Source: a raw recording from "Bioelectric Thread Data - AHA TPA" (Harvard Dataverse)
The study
The authors seed fibrin threads with human iPSC-derived cardiomyocytes (WTC-GCaMP6f line), meant to carry excitation between pieces of heart tissue, and test them by optical mapping.

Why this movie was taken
It is one of repeated, non-independent trials, paced or unpaced, on one preparation at day 2 of coupling: two linear engineered heart tissues (upright bars) bridged by one thread (crossbar). Here the left tissue is stimulated at 2 Hz; another trial has the same caption. Left panel: raw fluorescence of the voltage dye di-4-ANEPPS (per the data dictionary), grey. Right panel: -dF/F, 0-5%, black-purple-orange-pale yellow; the dye dims on depolarisation, so bright = depolarised. Trigger: 16 pulses, first at 0.29 s, then every 0.500 s; a stimulus does not imply a response. The whole recording, 0-8.18 s, is 409 frames of 20 ms, each averaged from 1 ms frames, so faster timing is lost. Change is against a running 2 s resting baseline, lightly smoothed, damped in dim areas. Motion is not corrected: flicker at edges and texture can be movement, and glow beside tissue scattered light. Use of a contraction blocker is not recorded; um per pixel unknown.

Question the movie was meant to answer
When the left tissue is paced at 2 Hz, where and when does the voltage signal change in the left tissue, the thread and the right tissue, and how does this relate to the stimuli?

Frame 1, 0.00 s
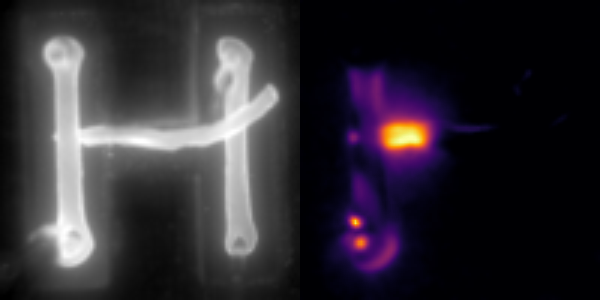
Two linear heart tissues built from cardiomyocytes stand side by side, bridged by a fibrin thread seeded with human iPSC-derived cardiomyocytes; the thread meets the left tissue mid-length, where a small stub on the far side is probably its other end, and crosses the right one, its free end projecting beyond. In cardiac muscle generally, an action potential starts when sodium channels open, and gap junctions pass current to neighbouring cells, which fire in turn. After only two days of contact, the thread can relay a beat only if its cells conduct along its length and have coupled electrically at both junctions. Pacing the left tissue at 2 Hz tests each of those links.

No recorded pulse has yet been delivered, but the preparation is not uniformly at rest. The thread segment nearest the left tissue gives the strongest depolarisation-type signal, ending abruptly partway along, and the stub is faintly active with it. The left tissue is only weakly active, in one patch above the thread and another below; two small foci near its lower end sit where an object, probably the stimulating electrode, touches it. The rest of the thread and the right tissue stay near baseline apart from faint edge streaks, which may be movement. The thread's cells may be firing spontaneously, or finishing an earlier beat; local contraction could also contribute. One frame cannot show where this activity began or whether it is spreading.

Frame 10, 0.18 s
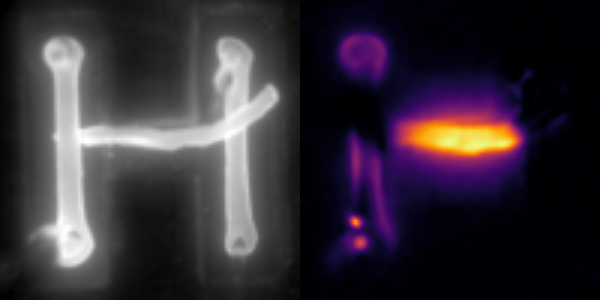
The cardiomyocytes in the thread are conducting an action potential away from the left tissue. The depolarised stretch seen earlier lengthens at a roughly steady pace until its leading edge reaches the near side of the right tissue. Its abrupt end at the start was therefore a travelling wavefront, and this orderly advance makes local contraction an unlikely main cause. Cell-to-cell current flow, probably through gap junctions, would explain such smooth spread.

Behind the front, the cells nearest the left tissue begin to dim, as expected if those that fired first repolarise first. The left tissue carries two separate weak beats, both moving upward: the one that was just above the thread now fills the upper end, and a second climbs both edges of the lower half toward the thread. The two lower foci barely change, so they do not belong to these beats. The right tissue shows no clear depolarisation yet.

All this precedes the first recorded pulse, so that pulse cannot be the trigger; the beats may be spontaneous or follow unrecorded pacing.

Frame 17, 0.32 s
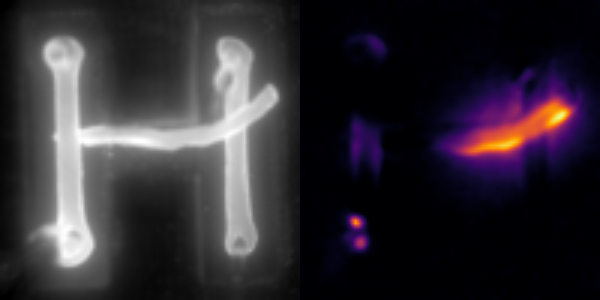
The thread's cardiomyocytes carry the same action potential across the right tissue and most of the way along the projecting free end. Repolarisation follows in the same direction: the cells toward the left tissue return to baseline first, so the depolarised stretch shortens from behind, as expected if cells recover roughly in the order they fired.

The right tissue shows no clear response above or below the crossing, only faint glow and edge streaks that scattered light or movement could explain. The thread's excitation has therefore not visibly captured it so far. Coupling may be absent, delayed, or too weak to bring the larger tissue to threshold.

In the left tissue, the earlier beat fades from the upper end while the following one leaves the lower half and gathers around the thread junction, so excitation there moves steadily upward. The first pulse, at 0.29 s, has produced no new depolarisation at the lower end by 0.32 s; refractoriness, response delay or failed capture are all possible. The two lower foci persist almost unchanged, unlike a passing beat.

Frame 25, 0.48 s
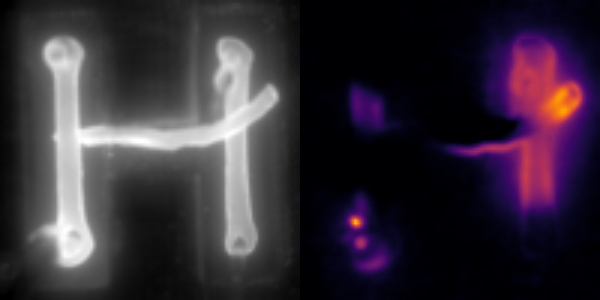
The right tissue's cardiomyocytes now fire, and the wave starts where the thread crosses them. Depolarisation appears on both sides of the crossing at about 0.36-0.38 s, then two fronts move apart. By 0.48 s one has reached the upper end, while the other has yet to invade the lower end. Coupling at this junction was therefore delayed rather than absent: the tissue beside the thread fires roughly 0.15 s after the thread's front reached its near side, and about 0.1 s after that front passed mid-crossing. The slender thread probably struggles to charge the larger tissue through few young gap junctions. A coincident spontaneous beat is possible, but the site of origin argues against it.

The thread's wave reaches the free tip and begins repolarising; a thin, nearly steady strip left along its edge fits contraction, since the thread itself shifts sideways. Because this beat began before the 0.29 s pulse, the pulse did not start it.

In the left tissue, weak signal appears around the lower end from about 0.40 s, a new beat that could be a late local response to that pulse, spontaneous activity or movement. The beat that was at the junction has meanwhile climbed just above it, and the thread beside it stays silent.

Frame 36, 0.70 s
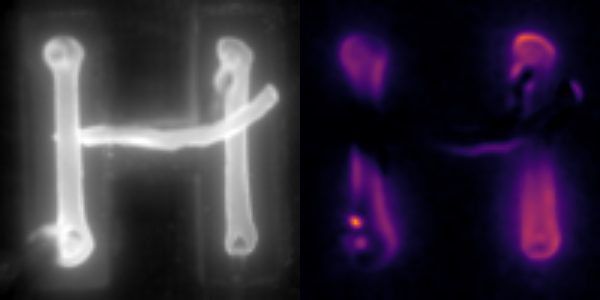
The right tissue's cardiomyocytes complete the beat that began at the thread crossing: the downward front fills the lower end by about 0.60 s. Repolarisation follows outward from the crossing, reaching baseline there by about 0.70 s while both ends stay depolarised, as expected if early-firing cells recover first. That order strengthens the case for thread-triggered capture. The projecting thread recovers too, leaving a rim at its tip. The thin strip along the thread now fades with the right tissue's recovery, as relaxation of a contraction would explain.

In the left tissue, weak signal leaves the lower end and climbs the edges toward the junction, while the beat above the junction moves into the upper end. The upper end fills about 0.58 s after it last did, longer than the 0.50 s pacing interval, so these are repeating beats but not yet an obvious response to each pulse; movement could still contribute. The thread next to the junction shows no new wavefront, so the beat that has just passed it has not visibly crossed. The next pulse comes at 0.79 s.

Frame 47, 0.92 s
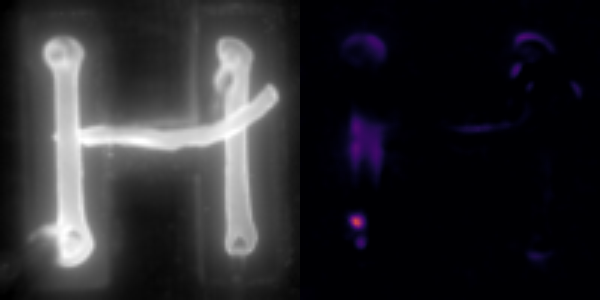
The right tissue's cardiomyocytes finish repolarising: recovery sweeps down from the thread crossing and reaches the lower end by about 0.88 s. Cells at both the crossing and the lower end stayed depolarised for roughly 0.3 s, so recovery largely retraces activation. The rims left at the ends and the free tip are probably movement. Along the thread, signal fades on one edge as it grows on the opposite edge, a sign of the thread shifting sideways as the tissue relaxes rather than firing again.

In the left tissue, the upper end fades while the weak lower signal clears from below and gathers around the junction. If this is voltage, one beat takes about 0.4 s to climb from the lower end to mid-length, slow beside the right tissue's downward front, which covered a similar length in about 0.2 s. The 0.79 s pulse has evoked no new lower-end depolarisation by 0.92 s, though any response may be delayed. The thread shows no clear new wavefront, and the two foci persist.

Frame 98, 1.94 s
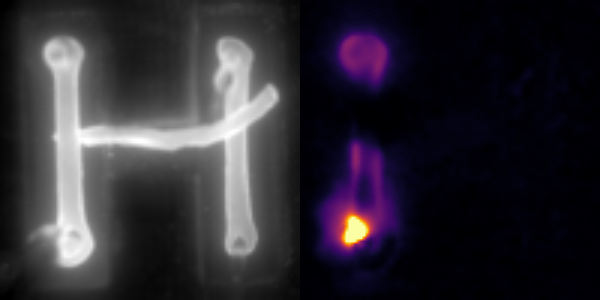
The left tissue's cardiomyocytes fire repeatedly, and each beat starts at the lower end and travels up. The beat that was at the junction fills the upper end by about 1.3 s. The next appears at the lower end by about 0.98 s, reaches the thread junction by about 1.44 s, passes above it by 1.60 s and fills the upper end by 1.94 s. Another begins at the lower end by about 1.53 s, while that one is still travelling. This regular order makes movement alone less likely. Each start follows a pulse (0.79, 1.29 s) by 0.2-0.25 s, which could suggest pacing, but beats pass the junction every 0.58 s, slower than the pulses, so the response is not one beat per pulse.

The thread and right tissue stay silent as these waves pass the junction, so the left-to-thread link fails for these beats. In unpaced trials of this preparation, left-tissue beats at least 0.9 s apart were all accompanied by thread beats, so the junction probably fails here because beats arrive too soon after one another. The thread's residual strip fades without a wavefront.

The lower foci nearly vanish by 1.26 s, then one intense patch grows and persists. It outlasts the passing waves and sits where the probable electrode touches, so displacement or a stimulation-site artefact is likelier than a beat.

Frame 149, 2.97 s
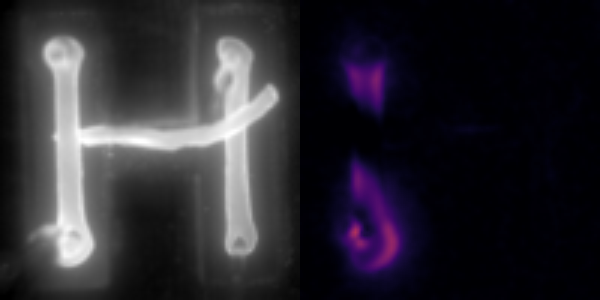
The left tissue's cardiomyocytes keep firing wave after wave at a rhythm slower than the pacing. One beat straddles the thread junction at 2.09 s and fills the upper end by 2.45 s. The next starts at the lower end by about 2.16 s, reaches the junction by 2.6 s and nears the upper end by 2.97 s, while another beat, begun by 2.77 s, climbs behind it.

The lower end is already depolarised at 2.29 s, as the pulse arrives, and again before the 2.79 s pulse, so those pulses cannot have started these beats. Junction passages are 0.56-0.60 s apart, against 0.50 s for the pulses. A focus near the lower end that the pulses do not capture fits better than one-to-one pacing. It is unlikely to be the tissue's resting pacemaker, because in unpaced trials of this preparation the left tissue beat only every 0.9-4 s and with roughly twice the signal. Electrode contact or the stimulation itself may have made that end fire fast.

The thread and right tissue stay silent as two waves pass the junction, strengthening the case for block there. The intense patch shrinks to two spots over several beats, again unlike an action potential.

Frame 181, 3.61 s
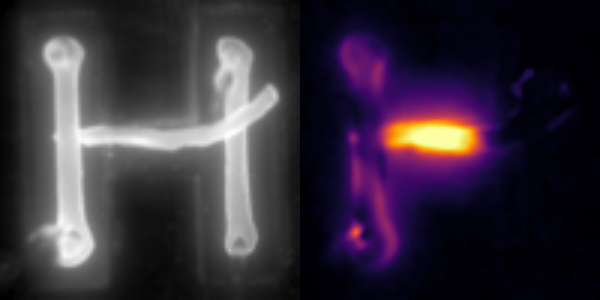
The thread's cardiomyocytes fire again. Depolarisation begins where the thread meets the left tissue at about 3.41 s, spreads along the thread, and about 0.03 s later lights the small stub on the tissue's far side. By 3.61 s the front is about two-thirds of the way to the right tissue. It starts after a left-tissue beat has spanned the junction from about 3.18 s and is moving on above it, with another already at the lower end. At 0.00 s, too, the thread was active near the junction while a left beat sat just above it. Block is therefore probably intermittent, with most beats failing and an occasional one bringing the thread to threshold after about 0.24 s, as few gap junctions would allow. A spontaneous thread beat coinciding by chance remains possible.

The 3.29 s pulse precedes this, but earlier pulses triggered no thread beat. Left beats still pass the junction 0.6 s apart, slower than the pulses. The right tissue stays silent. The strip along the thread precedes the front while the thread is not yet moving, so it is probably set by the coming contraction entering the running baseline.

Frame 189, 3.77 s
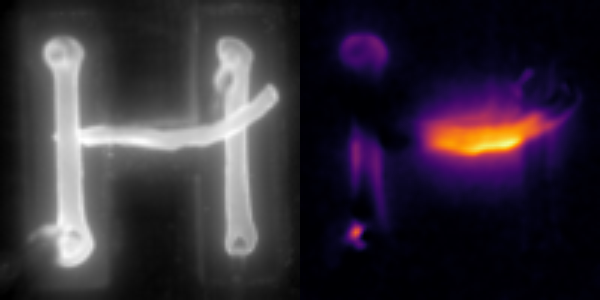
The thread's cardiomyocytes repeat the earlier relay toward the right tissue. Their front reaches its near side by about 3.70 s and has entered the crossing by 3.77 s. Recovery follows from the left-tissue end, where cells are back at baseline about 0.3 s after firing, so the excited stretch shifts along the thread. The advance slows by about a fifth as it nears the tissue and by nearly 40% inside the crossing, probably because the larger tissue draws off current; dimmer signal there could exaggerate this.

The right tissue shows no wave above or below the crossing, only faint streaks that scattered light or movement could explain. The previous capture took about 0.15 s, so silence is not yet failure.

In the left tissue, the earlier beat fades at the upper end while the next clears from the lower end and gathers just below the junction, beside newly recovered thread cells. No pulse falls within this interval, so this progression is the tissue's own conduction. The lower-end patch persists unchanged.

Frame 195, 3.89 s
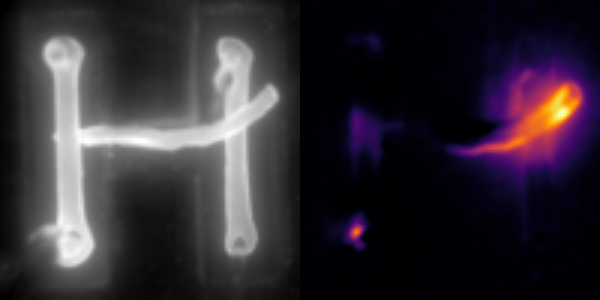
The thread's cardiomyocytes carry their beat through the crossing and out to the free tip, which is excited by about 3.87 s, so the larger tissue slows the wave without stopping it; beyond the crossing it regains its earlier speed. Recovery follows from the left-tissue side. By 3.89 s most cells between the tissues have repolarised; a lower-edge strip remains opposite a darkened upper edge, because the contracting thread has shifted sideways.

The right tissue is being captured. Its cells just above and below the crossing begin a steep rise at about 3.85 s, roughly 0.15 s after the front reached its near side. By 3.89 s signal has spread a short way in both directions while the nearby thread is no longer brightening, so scattered light cannot be the whole explanation.

In the left tissue, the upper end nears baseline and the next weak beat gathers at the junction. A faint extension into the adjoining thread from about 3.85 s does not advance and may be movement; those recently active cells may also still be refractory. The 3.79 s pulse evokes no new lower-end depolarisation by 3.89 s.

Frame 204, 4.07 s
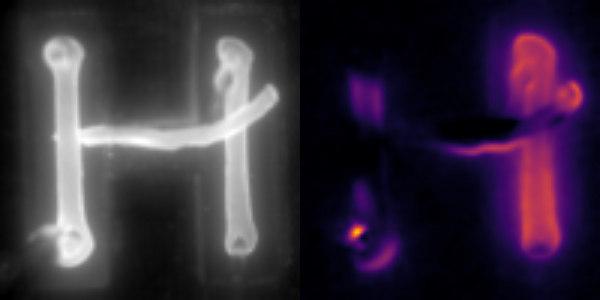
The thread's beat captures the right tissue again. Two fronts are clear of the crossing by 3.93 s: the upward one fills the upper end by about 4.01 s, and the downward one advances steadily to the lower end by 4.07 s. Both thread beats seen have now captured this tissue from the same site after about 0.15 s, so coincidental spontaneous beats look unlikely; the junction appears slow but functional.

The thread at the crossing repolarises by 4.05 s, before its tip, while the right tissue stays depolarised. No wave returns toward the left tissue, perhaps because the thread is still refractory. Its persistent lower strip is probably contraction.

In the left tissue, the beat passes above the junction as the faint extension into the thread fades without a front: this beat fails to cross. Another begins at the lower end by about 3.93 s, roughly 0.14 s after the pulse, which alone cannot establish capture.

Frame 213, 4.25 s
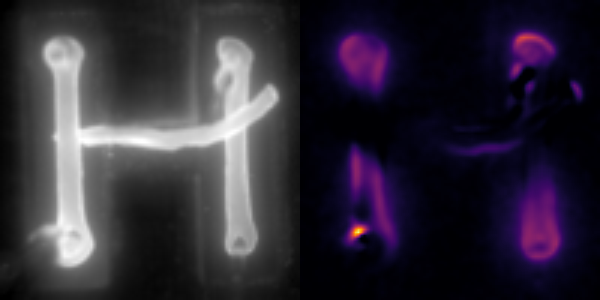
The right tissue's cardiomyocytes repolarise outward from the thread crossing, retracing the order in which they fired. Cells beside the crossing reach baseline by about 4.19-4.21 s, roughly 0.3 s after activation and close to the first captured beat, while both ends remain depolarised at 4.25 s. The free tip shrinks to a thin rim and the strip along the thread fades, as relaxation would explain; small paired bright and dark patches in the upper right tissue are probably movement too.

No wave returns through the thread, although its cells at the crossing had repolarised before the adjacent tissue did. They were probably still refractory, or coupling is too weak to re-excite them.

In the left tissue, one beat fills the upper end from about 4.17 s as the next leaves the lower end and climbs to just below the junction. No pulse falls here, so this is ongoing conduction. The adjoining thread stays silent, now rested for about 0.55 s, making the next arrival a useful test of block.

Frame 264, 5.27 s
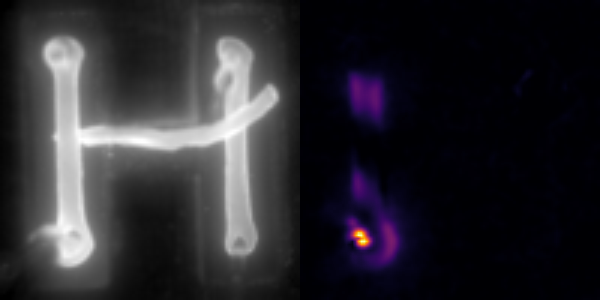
The left tissue's cardiomyocytes keep sending beats upward from the lower end, but none visibly enters the thread. One beat reaches the junction by 4.37 s, passes above it by 4.59 s and fills the upper end by 4.93 s. The next spans the junction from about 4.98 s, with another following by 5.27 s. The first arrives after the adjoining thread has rested more than half a second, so lingering refractoriness of the thread alone seems an unlikely reason for its failure; weak coupling fits better. The second has been at the junction for nearly 0.3 s by 5.27 s, longer than the 0.24 s that preceded the last thread beat, so it too appears to fail. A slow pacemaker in the thread itself remains an alternative to occasional transmission, though in unpaced trials the thread stayed silent for up to 3.8 s without a left beat.

Beats pass the junction 0.60 s apart despite pulses at 4.29 and 4.79 s, strengthening the case against one-to-one capture.

The right tissue is almost fully repolarised by 4.41 s and then stays silent: without a thread beat, nothing drives it. The strip along the thread, now on the opposite edge, fades without travelling, probably a baseline effect of the past contraction.

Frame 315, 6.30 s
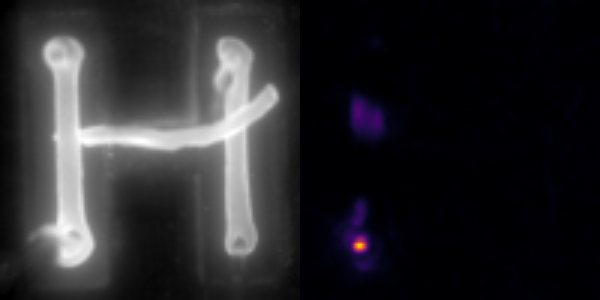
The left tissue's cardiomyocytes keep launching beats from the lower end, and none visibly enters the thread. The beat above the junction at 5.27 s fills the upper end by 5.45 s with the thread still silent, so it failed. The next straddles the junction at 5.59 s and reaches the upper end by 5.95 s, also without a thread wave. The one after has just passed above it, so its outcome is open.

Beats start at the lower end by about 5.69 s, before the 5.79 s pulse, and again near 6.30 s, just as a pulse arrives. Beats pass the junction 0.57-0.58 s apart, so the pulses do not capture them one for one. Starts at the lower end are less even, about 0.65 and then 0.62 s apart, so the pulses may still shift the timing of cells near the electrode, as brief stimuli reset the rhythm of other human stem-cell-derived heart cells (PMC12900431).

The thread's silence does not exclude its own pacemaker: its two beats were roughly 3.5 s apart, so another might come near 7 s. The right tissue, undriven, stays silent. The lower-end patch merges into one spot and still outlasts every beat.

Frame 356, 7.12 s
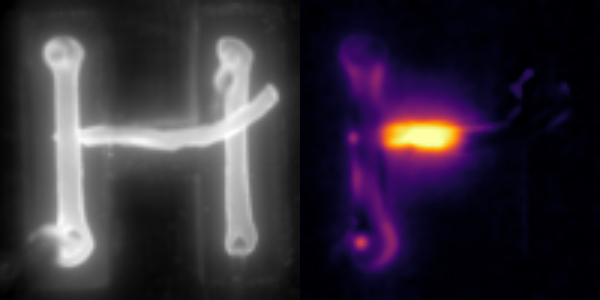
The thread's cardiomyocytes fire a third time, again from the left-tissue end. A small patch where the thread meets the left tissue depolarises at about 6.95 s, the stub on the far side follows within about 0.03 s, and by 7.12 s the front is more than halfway to the right tissue. Cells nearest the junction are already slightly dimmer, perhaps beginning recovery.

This beat comes about 3.54 s after the last, as a slow thread pacemaker near the junction could also predict. Yet it starts about 0.24 s after a left-tissue beat reached the junction, the same delay as before to within a frame, and exactly six left-tissue beats later. A fixed delay after the left beat favours occasional transmission, with five beats failing and the sixth crossing. The left beats could also nudge a slowly depolarising thread to threshold.

The preceding left-tissue beat, open at 6.30 s, fills the upper end by 6.58 s without a thread wave: it failed. The right tissue remains silent; the strip along the thread precedes the front while the thread is still, so it is probably a baseline effect of the coming contraction.

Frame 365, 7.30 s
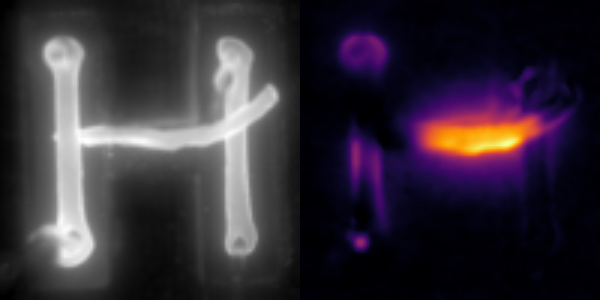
The thread's cardiomyocytes carry their third beat into the right-tissue crossing, repeating the earlier relays. The front reaches the near side by about 7.24 s and is within the crossing by 7.30 s, slowing by about a fifth on the approach and nearly 40% inside; current drawn off by the larger tissue would explain this, though dim signal there may exaggerate it. Recovery follows from the left-tissue end. The right tissue shows only glow and edge streaks, and the previous delay puts capture near 7.4 s.

The left tissue's upper end fills by about 7.2 s and then fades, while the next beat clears from the lower end and gathers below the junction, almost exactly as at 3.77 s.

The thread's front has now reached this tissue three times, at intervals of about 3.51 and 3.54 s, each six left-tissue beats. The repeated phase favours left-tissue influence over an independent pacemaker. Seven pulses span 3.50 s here, but a second trial paced with the same pulse train argues against pulse timing as the trigger: there the thread fired 3.10 s apart, after five slower left beats, which is not a whole number of pulses. It is too soon to judge the 7.29 s pulse.

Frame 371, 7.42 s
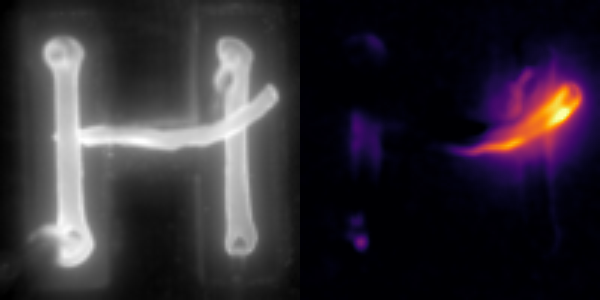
The thread's cardiomyocytes carry their third beat beyond the right tissue to the free tip, which is excited by about 7.40 s. The interval since the previous beat, about 3.54 s, is the same at the left junction and at the tip, as expected if each beat takes the same path at the same speed. Recovery again follows from the left-tissue side. A thin lower-edge strip trails behind the excited segment opposite a darkened upper edge, repeating the pattern of a contracting thread shifting sideways.

The right tissue is starting to fire. Its cells next to the crossing rise steeply from about 7.38 s, roughly 0.15 s after the thread's front reached the near side, and by 7.42 s signal extends a short way above and below. Light scattered from the bright thread adds to it, but the spread outward matches the start of the earlier capture.

In the left tissue, the upper end nears baseline while the next weak beat gathers at the junction. The adjoining thread stays silent, though it may still be refractory. A faint second spot at the lower end by 7.40 s is too small to count as a response to the 7.29 s pulse.

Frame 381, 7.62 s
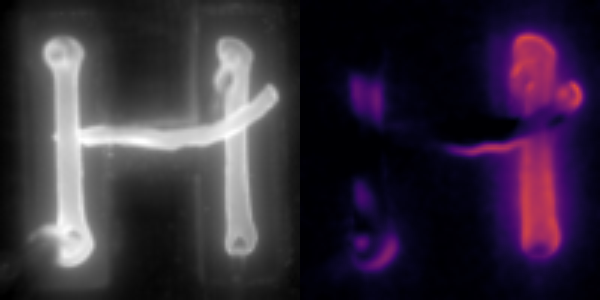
The thread's beat captures the right tissue for the third time, from the same site. Two fronts are clear of the crossing by 7.46 s: the upward one fills the upper end by about 7.56 s, and the downward one moves steadily, nearly filling the lower end by 7.62 s. All three visible thread beats have captured, each about 0.15 s after the front reached the near side: the right junction is slow but reliable, unlike the left one.

The thread repolarises at the crossing by 7.58 s while its tip lags, and no wave returns. Its lower strip again looks like contraction.

In the left tissue, one beat passes above the junction without a thread wave as another starts at the lower end by about 7.46 s, some 0.17 s after the pulse. A start occurred near 3.93 s, so the left rhythm and the thread-to-right relay both repeat after about 3.53 s. That supports linkage between them.

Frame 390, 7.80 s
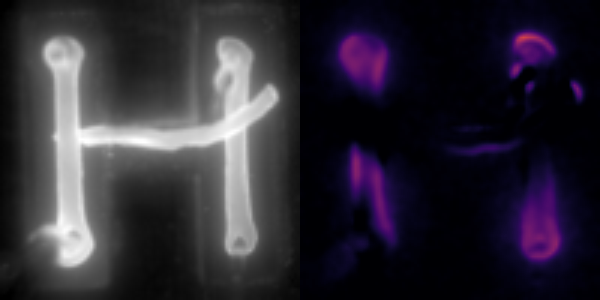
The right tissue's cardiomyocytes repolarise outward from the thread crossing, in the order they fired. Cells beside the crossing reach baseline by about 7.74-7.78 s, roughly 0.35 s after activation, while both ends remain depolarised. All three captured beats have now recovered in this order. The free tip shrinks to a rim, and the thread's lower strip fades as a faint streak appears on its opposite edge, as a thread relaxing sideways would produce. Paired bright and dark patches in the upper right tissue also suggest movement. No wave returns through the thread.

In the left tissue, one beat fills the upper end by about 7.74 s while the next leaves the lower end and climbs to just below the junction, matching 4.25 s about 3.53 s later. That climb is well under way before the last pulse at 7.79 s, so this pulse cannot have caused it. The lower-end spot nearly vanishes as this beat leaves. Any response to the pulse itself is still to come, but a start near 8.05 s is expected from the tissue's own rhythm.

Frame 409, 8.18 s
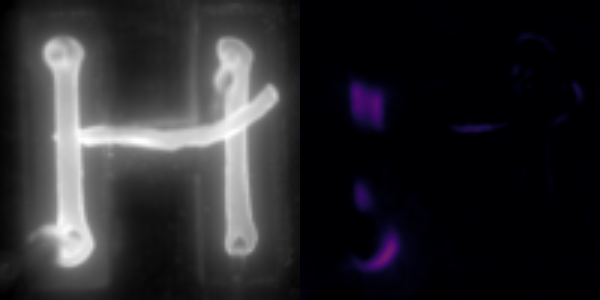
The left tissue's cardiomyocytes send another beat past the thread without exciting it. The beat reaches the junction by 7.96 s and lies wholly above it by 8.18 s, while the thread next to it, long since recovered, stays silent; only a response later than 0.24 s would fall outside the recording. The next beat starts at the lower end by about 8.03 s, as the tissue's own rhythm predicted. It also follows the 7.79 s pulse by about 0.24 s, so the slippage against earlier pulses remains the evidence against capture. The lower spot has gone; what remains there is the new beat.

The right tissue's lower end recovers by about 7.98 s and stays silent. The stationary strip along the thread is probably a baseline effect of the past contraction.

Overall, the left tissue beats about every 0.59 s, not captured one for one by the 2 Hz pacing, although lower-end starts shift with pulse timing. The thread fired three times, 3.51-3.54 s apart, and captured the right tissue each time. A fixed delay after every sixth left beat makes occasional crossing likelier than a thread pacemaker, but three beats cannot prove it.

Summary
Cardiomyocytes in two heart tissues and a bridging thread each fire action potentials, and a beat passes between them only if neighbouring cells conduct and each junction is coupled.

The left tissue beats throughout. Weak waves leave its lower end, where the electrode probably touches, about every 0.59 s, climb past the thread junction and fill the upper end. Most left-tissue beats produce no wave in the thread.

The thread fires three times, always from its left-tissue end: already under way at 0.00 s, then starting at about 3.41 and 6.95 s. Its front reaches the right tissue at about 0.18, 3.70 and 7.24 s and continues to the free tip. The right tissue fires about 0.15 s later each time, beginning at the crossing near 0.36, 3.85 and 7.38 s, and spreading to both ends. Cells recover in the order they fired, roughly 0.3 s later. Between thread beats the right tissue stays silent, so it probably depends on the thread. Residual strips on the thread's edges come from its contraction, partly through the running baseline.

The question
The movie answers this in large part. Where and when excitation travels along the thread and into the right tissue is clear (0.00-0.70, 3.41-4.25, 6.95-7.80 s). The pulses do not capture the left tissue one for one: its cycle is about 0.59 s, not 0.50 s, and beats start before some pulses (2.29, 5.79 s) and after others (7.79 s). They are not without effect, because intervals between lower-end starts vary from about 0.53 to 0.65 s with pulse phase, in the same way in a second trial with the same pulses. The first thread beat precedes the first recorded pulse. Left-to-thread conduction mostly fails (4.37-4.59, 7.96-8.18 s); the two thread beats whose start is seen each begin about 0.24 s after a left beat reaches the junction, six left beats apart. The weak left signal may include movement.

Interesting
1. The left junction probably passes only about one left beat in six. In the second paced trial it was one in five, 3.10 s apart, which is not a whole number of pulses. In two unpaced trials, with beats at least 0.9 s apart, every left beat was accompanied by a thread beat. That points to rate-dependent block, as premature impulses are known to fail where gap-junction coupling changes (modelled in PMC4267181); a thread pacemaker nudged by left beats is not excluded. Engineered tissue grafted into rabbit hearts also followed intermittently, at 2:1 to 4:1 (PMC12477673). I am fairly sure of the ratio, moderately of the cause. Stepping the left rate from slow to fast would test it.

2. The right tissue fires about 0.15 s after the thread's front reaches it and never visibly fails. The thread wave slows by nearly 40% inside the crossing and recovers beyond it. Probably a slender source charges a large load through few gap junctions. The delay is well supported, the mechanism only moderately. Pacing the thread, weakening gap junctions and later connexin imaging would test it.

3. Left-tissue waves take about 0.4 s from lower end to junction, twice as long as the right tissue's downward front needs for a similar length, and give about half the signal they gave in unpaced trials, while the right tissue's signal is little changed. Incomplete recovery at the fast rate would explain this; damage near the electrode could add to it. That unpaced tissue beats only every 0.9-4 s suggests the fast focus was brought on by stimulation or electrode contact. I am moderately sure. Recording with the electrode in place but no pulses, and contraction blocked, would test it.

